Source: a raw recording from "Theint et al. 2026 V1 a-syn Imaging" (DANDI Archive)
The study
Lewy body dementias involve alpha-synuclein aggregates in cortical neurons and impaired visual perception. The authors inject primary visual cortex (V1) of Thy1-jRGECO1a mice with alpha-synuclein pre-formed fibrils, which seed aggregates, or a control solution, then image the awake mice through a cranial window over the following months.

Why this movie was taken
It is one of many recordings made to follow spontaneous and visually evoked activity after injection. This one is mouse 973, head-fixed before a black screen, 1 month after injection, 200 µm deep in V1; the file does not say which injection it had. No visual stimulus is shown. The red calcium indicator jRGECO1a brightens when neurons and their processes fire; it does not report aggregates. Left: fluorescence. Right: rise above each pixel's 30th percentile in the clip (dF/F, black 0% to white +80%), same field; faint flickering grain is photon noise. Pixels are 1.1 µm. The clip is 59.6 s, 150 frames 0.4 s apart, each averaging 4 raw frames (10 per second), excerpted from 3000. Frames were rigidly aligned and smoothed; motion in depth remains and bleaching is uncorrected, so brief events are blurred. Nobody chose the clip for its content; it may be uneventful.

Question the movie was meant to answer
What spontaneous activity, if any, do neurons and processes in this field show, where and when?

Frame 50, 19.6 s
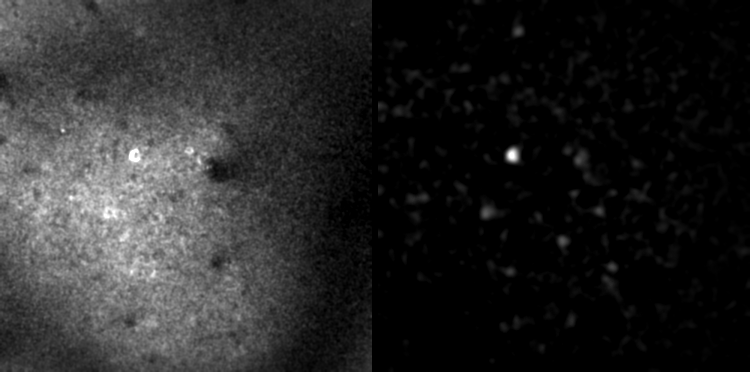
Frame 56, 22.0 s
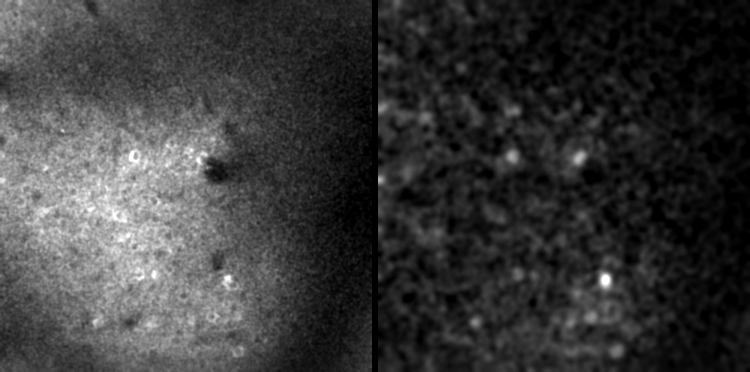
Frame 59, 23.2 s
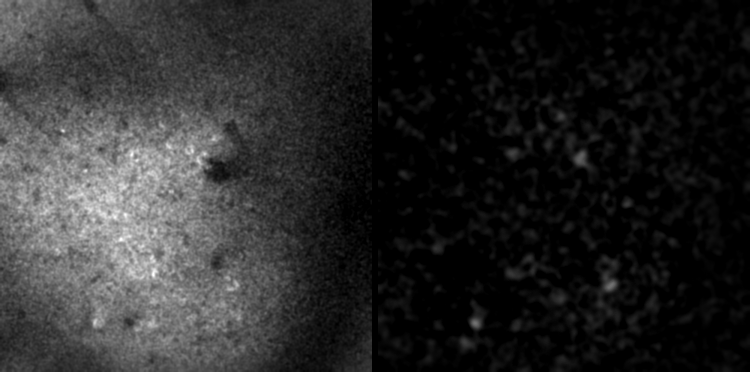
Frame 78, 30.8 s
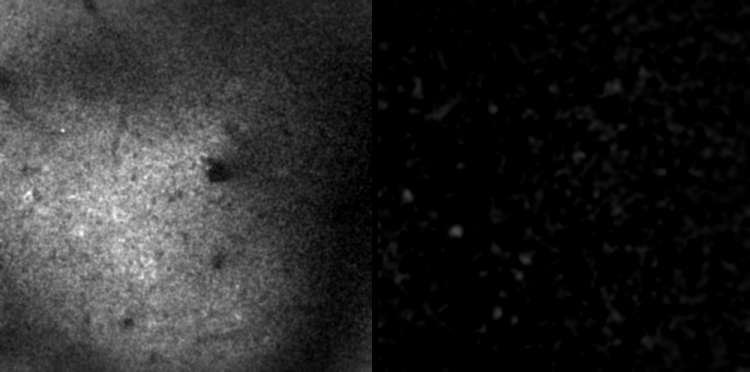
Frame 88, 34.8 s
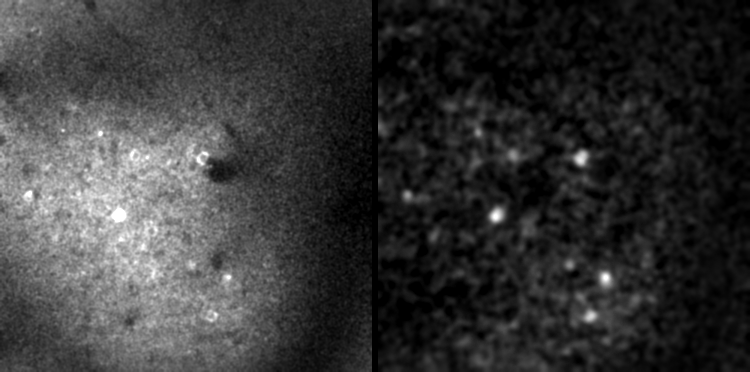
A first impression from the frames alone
At least four of the same cells are co-active at 22.0 s and again at 34.8 s. Seen: in the close-ups, four active positions at 22.0 s match four at 34.8 s, although the events are 12.8 s apart. A new central neuron is added at 34.8 s. This weakens the summary's statement that each event had a different mix of cells. Established: cortical ensembles in V1 can reactivate spontaneously without visual input. Inference: a recurrent or commonly driven ensemble may be re-engaging. The gap cell also fires without the full set at 28.0, 36.8 and 52.4 s, which argues against one simple visibility switch. A repeated return to the same focal plane could still reveal the same cells.

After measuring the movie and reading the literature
Same four cells light up twice, possibly by chance
In an awake mouse's visual cortex the same four spots brightened together twice, 13 seconds apart, but most of the cells active at those two moments differed, and one minute of recording cannot tell a returning group from chance overlap.

The test that would decide this, joint activation across all 3000 raw frames with depth displacement and behaviour, cannot be run here, and the population test on this one-minute clip came out against recurrence.

What is seen is firm. Four of four named positions exceed four noise deviations together at 22.0-22.4 s and 34.8 s, and in no other frame. Three are ring-shaped somata at unchanged places; the fourth is a small compact body touching a different soma that is visible at the first moment but not clearly at the second. The central ring was already active from 18.0 s. At 36.8 s three of the four fire together, so that is not a lone gap-cell event.

The overlap is partial: 15 of 96 sites are active around the first moment, 13 around the second, and 5 in both, where 2.9 are expected with event size and each cell's activity kept (p 0.13; at a stricter threshold 4 against 1.7, p 0.043, uncorrected). Over the clip, repeated sets are no commoner than chance, also when slow drift is kept in the null. Two results oppose a simple chance reading: only 7 of 8515 separated frame pairs share as many sites as frames 56 and 88, and the test found an implanted four-cell repeat in only 2 of 12 tries at the usual threshold, though 10 of 12 at the stricter one. A group of four is therefore neither shown nor excluded. Three of five other movies do show recurrence on two of three statistics; whether depth or state changes cause it there is untested.

Could processing have produced it? Averaging four raw frames blurs onset order within 0.4 s, so 'together' means within that time. The 60-s excerpt gives only two events. The right panel's percentile baseline did not create them, since the left-panel fluorescence shows them. Sideways motion is below a pixel. Depth motion is uncorrected: background texture at the two moments was more alike than usual, less so with wider masks and not in every quadrant, which suggests cell glow or neuropil more than a plane shift but does not exclude one.

I judge (inference) partial overlap of shared spontaneous activity at about 55% and a small co-driven group at about 35%. Cause is untested. Recurring spontaneous ensembles in awake mouse V1 are established by Perez-Ortega et al. (PMC8376248), leaving nothing general as new. The source paper could not be opened and the injection is unknown, so nothing here bears on synuclein.

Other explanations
1. A small recurrent or selectively co-driven group (about 35%). For: 2 joint events of all four, three of the four again at frame 93, trace correlations 0.16-0.49, and a single-frame match in the top 0.1% of pairs (neighbouring frames are not independent and the pair was chosen). Against: post hoc cells, only 2 events in 60 s, no population excess, and the ring was already active 4 s earlier.

2. Return of the same focal plane (about 7%). For: texture outside detected sites at 56-57 and 88-89 was unusually alike with a 10-px exclusion (99.9th percentile, between the 10% and 20% implants), and texture similarity predicted cell-set similarity (r 0.16, 0 of 130 rolled nulls). Against: with the four sites masked by 25 px and others by 18 px, likeness falls to the 77th percentile and r to 0.05 (p 0.06); at 14 px they are still 92nd percentile and p 0.023. The upper-right quadrant shows none (28th percentile), while the lower two stay at 96-97th. This fits cell glow or neuropil better than a field-wide plane change, but wider masks also leave fewer pixels. Axial motion is not excluded; there is no reference stack.

3. Noise or display artefact (about 2%). Against: 5-14 SD for most sites, ring shapes, 0 negative-polarity detections at the same threshold.

4. Sub-point, compatible with any of these: the compact body is a dendrite or out-of-plane soma and not a full soma (about 60%; inferred from size and separation).

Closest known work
Nearest: PMC8376248 (opened, passages), Perez-Ortega et al. 2021, Long-term stability of cortical ensembles. Same: awake head-fixed mice, two-photon, V1 layer 2/3, spontaneous co-activation of the same neurons tested with circular shifts and Jaccard similarity; ensembles recur within 5-min sessions and over weeks. Differs: GCaMP6, static blue screen, no synuclein, far more data. What is left as new: nothing general; only an untested instance in this indicator line and dataset.

PMC8643497 (opened, passages), alpha-synuclein fibril model. Same: awake two-photon imaging, pairwise correlations against circular shifts. Differs: S1, striatal seeding, 9 months; correlation raised during whisking, no group difference in stationary epochs; no recurring ensembles in the passages read.

PMC6181368 (opened, passages), Thy1-jRGECO1a lines. Same indicator mice, V1 included. Reports lysosomal accumulation and no nuclear filling; no ensemble analysis in the passages read.

PMC11015011 (not opened, abstract), V1 ensembles during visual stimulation.

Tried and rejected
- First population test used sites only 9 px apart: 6 shared, shifted-null p 0.0025, hypergeometric p 0.0075. Superseded because one soma could count as several sites and circular shifts ignore shared event size. Event-size-preserving swaps gave p 0.075, although clip-wide top-5 similarity on those same 9-px sites exceeded the null (0.288, null 95th percentile 0.269). With one site per soma that excess is gone (0.311 against 0.311).
- A shift-only version over all movies also showed excess in most; superseded for the same reasons.
- My earlier 8-cell implant (5 of 5 found) overstated power; a check replaces it.
- Vessel darkness as a depth proxy was too noisy.
- Focal-plane similarity weakened with wider masks.
- The 'frames most like 56/57/88/89' ranking in a check is circular for those four and was ignored.

